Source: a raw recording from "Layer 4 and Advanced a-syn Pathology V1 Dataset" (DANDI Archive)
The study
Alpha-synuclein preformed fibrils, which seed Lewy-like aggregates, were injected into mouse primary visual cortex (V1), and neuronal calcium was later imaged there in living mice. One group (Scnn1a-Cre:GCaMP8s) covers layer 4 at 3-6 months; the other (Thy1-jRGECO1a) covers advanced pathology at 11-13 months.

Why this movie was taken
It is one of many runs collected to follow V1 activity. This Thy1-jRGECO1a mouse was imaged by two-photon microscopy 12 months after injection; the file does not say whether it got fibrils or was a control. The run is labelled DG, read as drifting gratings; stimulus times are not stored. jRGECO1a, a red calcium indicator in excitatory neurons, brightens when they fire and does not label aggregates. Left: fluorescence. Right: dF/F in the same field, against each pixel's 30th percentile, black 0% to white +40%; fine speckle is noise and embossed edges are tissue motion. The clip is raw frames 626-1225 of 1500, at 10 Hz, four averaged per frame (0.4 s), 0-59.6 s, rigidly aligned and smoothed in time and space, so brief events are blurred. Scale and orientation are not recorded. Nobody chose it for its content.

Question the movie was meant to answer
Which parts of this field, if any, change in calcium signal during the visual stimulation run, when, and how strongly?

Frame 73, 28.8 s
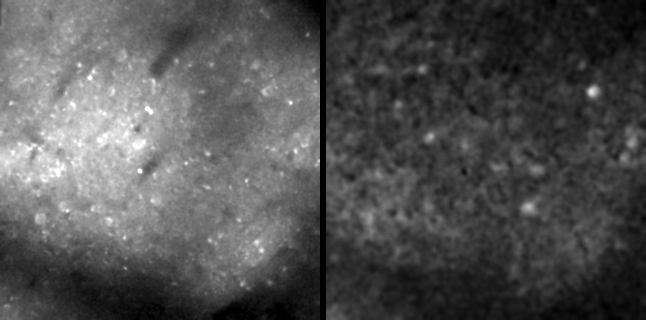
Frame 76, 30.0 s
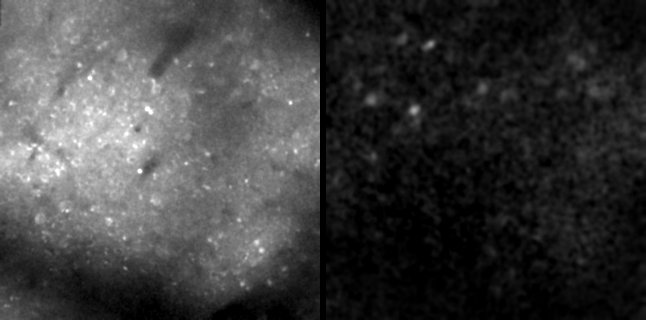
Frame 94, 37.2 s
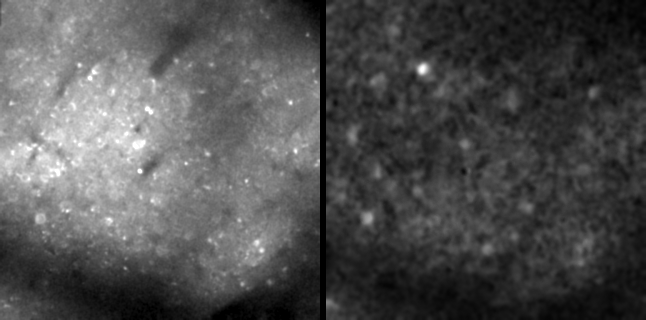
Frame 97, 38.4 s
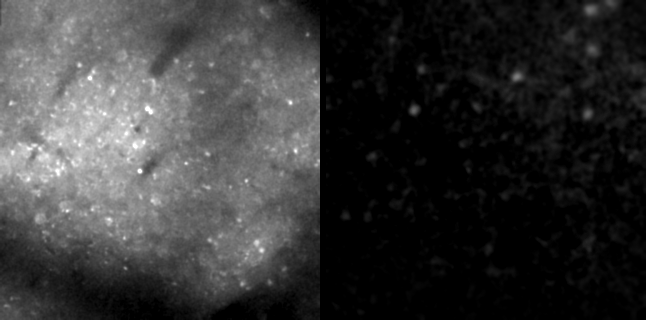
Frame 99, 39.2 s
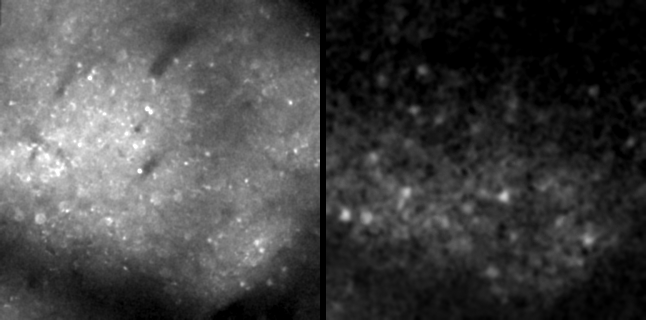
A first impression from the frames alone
A second, half-cycle response in the upper field that becomes prominent late in the run. Seen: taking 0 s as phase zero of a 4 s cycle, the main lower-first rises fall mostly near phase 3.6-0.8 s. A separate upper-field rise recurs near phase 1.6-2.4 s: 25.6-26.0, 34.0-34.4, 41.2-41.6, 46.0-46.4, 50.0, 53.6-54.0 and 58.0 s. It starts at about 3-5%, reaches about 9% at 50.0 s, and at 54 and 58 s is a shared peak in its own right. Peaks that look irregular in the summary (50, 54, 58 s) therefore fit the same 4 s clock, half a cycle later. Inference: two neuropil populations may answer the two halves of a stimulus cycle (grating and blank, or onset and offset), with their balance shifting over the minute. That goes further than one wave arriving 0.7 s late in the upper right. A fixed delay should not produce a separate upper peak 2 s later or change the relative sizes.

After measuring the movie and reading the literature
Cortex patches peak at two different cycle times
In one mouse's visual cortex, the upper right of the imaged field has its largest background calcium rise about 1.2 seconds after the lower field in a repeating 4-second cycle, as a separate second rise in most cycles, while the strengthening of that rise over the minute is shared by the whole field.

What cannot be tested comes first: stimulus times are not stored, so whether any rise answers grating onset, offset or blank is inference, and only 150 averaged frames of one run are available.

Visual cortex here followed a 4.0 s cycle. All four grating-labelled movies have the 0.25 Hz rhythm, one weakly; neither spontaneous movie does. Among 70 active spots, 19 are locked to it, against 0-2 at nearly all other frequencies.

Within the cycle the field divides. Of 400 blocks, 293 peak at 0.4-0.8 s and 105 at 2.0 s, with 2 between. In the upper right a small shoulder is followed by a larger peak at 2.0 s (+4.0%), when the lower left is already below its mean. A local peak at phase 1.6-2.4 s occurs in 11/15 upper-right cycles and 1/15 lower-left cycles. A map learnt from half the cycles predicts all 15 held-out cycles. No lag, 10-lag filter or slow decay of the lower trace removes the peak. The upper left hardly shares it (6/15 rise, 0/5 early), and the gap is about 1.2 s, not half a cycle.

The shift of balance is not supported. The second rise grows in the upper right (-0.1, 2.5, 5.9% by thirds), but the lower left climbs as much (-8.4, -6.3, -1.1%), and the difference is flat (rho -0.24, p=0.39). Scaling the lower trace gives only borderline upper trends. Upper-right peaks at 2.0 and 6.4 s show it is not purely late, though it is not a net rise in the average of the first third.

One of three other grating movies, from another mouse, has a clear two-patch split (15/15 held-out cycles), late at a similar raw-frame phase. None has the doubled peak. The same mouse's other field has only a small difference (12/15, 1.65%).

Could processing make it? Four-frame averaging and 1-2-1 smoothing blur time, so they could merge peaks or shift them by a fraction of a second, but act alike on every pixel and cannot create opposite timing in two patches or a 4 s rhythm confined to grating runs. The 30th-percentile baseline rescales each pixel without changing timing. The excerpt can exaggerate growth. Lateral motion is under 0.08 px, with a modest 0.25 Hz component vertically; axial motion was not measured.

The likeliest reading is patches weighting two stimulus events differently, by retinotopy or response type; slow luminance drift across a retinotopic map is a live rival. Grating-driven neuropil (PMC5519560), delayed V1 responses and ON/OFF domains are known. No paper on this dataset was found, and treatment is unknown, so nothing follows about alpha-synuclein.

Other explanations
1. One response arriving later, or decaying more slowly, in the upper field: lag, 10-lag filter and exponential decays leave 3.3-4.4%; about 5%. 2. Slow luminance modulation or a grating drifting at 0.25 Hz, giving retinotopic phase: the 0.25 Hz phase map is continuous (0.4-1.8 s), which favours it, but peak times fall in two groups (2/400 between), which does not; temporal frequency unknown; about 20%. 3. Chance field-wide fluctuations landing at phase 2 s: p=0.0003 or below for the difference, so under 2% for the second component, but about 50% for the late growth, since 53.6-54 s and 58 s also peak in lower regions. 4. Field-wide adaptation or the order of grating directions behind the growth: untestable here; about 35%. 5. Movement or light leak: shift SD under 0.08 px, correlation with upper right about -0.02; however the vertical shift has a modest 0.25 Hz component (ratio 4.8) and correlates -0.31 with the lower trace. Axial motion was not measured; under 5%. 6. Alpha-synuclein pathology: treatment unknown; untestable.

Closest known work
Nearest: PMC5519560 (opened, passages): mouse V1 neuropil responds strongly and reliably to brief gratings (0.5-0.6 s, 1.5 s grey) and its stimulus-independent activity is coherent over the surface. Same signal; the passages read do not report patches with different peak times in one cycle. What is left as new is only that: two-group timing in one field. PMC4537103 (opened, passages): long-delayed second V1 response after grating flashes; similar two-peaked form, but not evident in LFP for flashes over 200 ms and no spatial split in passages read; it cites a well-known OFF response. PMC9072422 (opened, passages): ON/OFF domains in mouse V1 by sparse noise, median areas about 5,750 and 8,520 square micrometres; similar idea, scale here unknown. PMC8643497 (opened, passages): cortical activity after striatal fibril seeding, GCaMP6s; no grating response in passages read. PMC5370321, PMC7366664 (not opened): retinotopic biases for colour and motion.

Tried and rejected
Fixed delay, 10-lag filter, exponential decay. Growth specific to the upper field (borderline after scaling). Second peak in every DG run. Light leak, saturation, duplicate frames. Other fold periods gave split-half r of 0.12 or less against 0.76. Fixed upper-right-minus-lower-left contrast in other movies: p=0.003 (rec_16238602), 0.016 (rec_16238486), 0.52, and 0.97 and 0.053 in the spontaneous runs; the last is close to the threshold, so a single p near 0.02 is weak evidence. The sharpness measure (r=-0.72 with upper-right brightness) is divided by brightness and does not settle focus. Excluding active pixels left the upper-right cycle unchanged. Not possible: alignment to stimulus, full raw runs.

